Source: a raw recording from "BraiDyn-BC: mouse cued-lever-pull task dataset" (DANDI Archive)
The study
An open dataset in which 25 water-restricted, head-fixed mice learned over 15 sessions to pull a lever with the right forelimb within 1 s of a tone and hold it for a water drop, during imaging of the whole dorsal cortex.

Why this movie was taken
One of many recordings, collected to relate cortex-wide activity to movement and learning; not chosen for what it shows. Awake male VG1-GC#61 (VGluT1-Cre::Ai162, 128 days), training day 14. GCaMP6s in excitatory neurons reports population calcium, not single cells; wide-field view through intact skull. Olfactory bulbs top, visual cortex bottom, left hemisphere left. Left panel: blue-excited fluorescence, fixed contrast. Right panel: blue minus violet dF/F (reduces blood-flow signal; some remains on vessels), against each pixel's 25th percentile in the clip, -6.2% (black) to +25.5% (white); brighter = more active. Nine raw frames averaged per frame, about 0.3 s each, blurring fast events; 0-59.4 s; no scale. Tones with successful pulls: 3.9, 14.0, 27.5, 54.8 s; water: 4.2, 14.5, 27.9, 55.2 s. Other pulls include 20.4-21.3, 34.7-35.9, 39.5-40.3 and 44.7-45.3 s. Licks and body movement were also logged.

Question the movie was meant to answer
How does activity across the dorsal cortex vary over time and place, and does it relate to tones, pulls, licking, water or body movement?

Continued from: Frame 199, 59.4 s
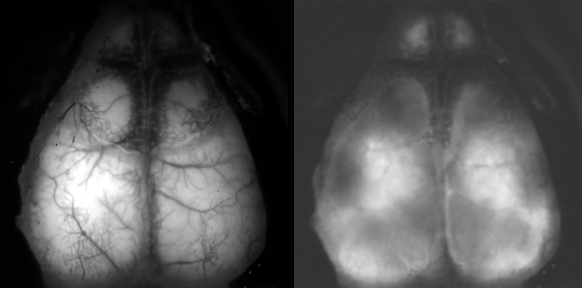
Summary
Dorsal cortex works here as linked bilateral networks, driven by thalamic, callosal and long-range input, whose excitatory populations repeatedly switch between a few regional states. A central somatosensory state, probably limb and trunk, opens the movie, fades by 3.9 s and returns during or after every sustained pull. A frontal and visual surge appears near 14.1, 20.1, 26.1, 34.8, 39.3 and 44.1 to 44.4 s, usually while somatosensory cortex is low; frontal cortex surges largely alone at 24.6 s and visual cortex alone at 42.0 s. Between these come quiet periods, deepest at 43.5 to 43.8 s, when much somatosensory and visual cortex reaches the display floor while anterolateral frontal cortex stays active. By 59.4 s the cortex is again broadly active, resembling 0.0 s. Activity is mostly bilateral, as in other work on ongoing cortical activity (PMC6510533).

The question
Yes for place, time, pulls and body movement; only partly for the rest. Central somatosensory activity follows body movement closely: over 2 s bins its correlation with the load sensor is 0.86, and 0.81 to 0.91 in three comparison clips, one of them at rest without rewards. Frontal activity relates instead to pulls (about 0.6 at zero lag), and visual activity tends to come 0.3 to 0.6 s before them. A left forelimb-territory bias of 3 to 5% dF/F fits right-limb feedback in four of nine sustained pulls (around 5.7, 15.9, 40.2 and 56.4 s) but is absent in others. Water is not needed for the somatosensory state (21.0, 35.7, 40.2 and 45.6 s), nor is licking (45.6 s). Activity precedes the 27.5 and 54.8 s tones, and every tone is followed by a pull, so a tone response cannot be isolated.

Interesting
1. Frontal or visual surges are followed by somatosensory activity within about 1 s when a pull comes with them (14.1, 20.1, 34.8, 39.3, 44.4 s), but by somatosensory silence when none does (24.6, 26.1, 42.0 s). The surge may be a state from which movement can start, with limb feedback filling somatosensory cortex only if it does. I am confident of the order, not the cause. The surges are equally large before blood correction. Some GCaMP6 lines show brief, large interictal-like events (PMC5604087), and these frames cannot exclude that. Test: field-potential recording, with pupil and body video, aligned to surges with and without pulls.

2. The midline sinus brightens at the start of each sustained pull and fades at release (correlation 0.91), with no measurable tissue shift, and ignores the surges themselves. This fits brief venous emptying with effort, like the early haemoglobin loss in draining veins of running mice (PMC11931294). Confidence is high for timing and moderate for cause; in another session of this mouse some pull bouts lacked it. Test: measure haemoglobin and sinus diameter against pull force.

3. The olfactory bulbs brighten late in or after several pulls (21.9, 37.5, 41.1, 46.5 s), about 0.6 to 0.9 s behind somatosensory cortex, and also track body movement, perhaps through sniffing. The timing is moderately certain; sniffing is a guess. Test: record breathing, and block nasal airflow.

4. Probable primary visual cortex is dimmer than its surround at 26.7, 34.8, 42.3 and 59.4 s, suggesting that higher visual areas can be recruited separately. Confidence is low to moderate because area borders are inferred. Test: map retinotopy in this mouse, then repeat in darkness with eye tracking.

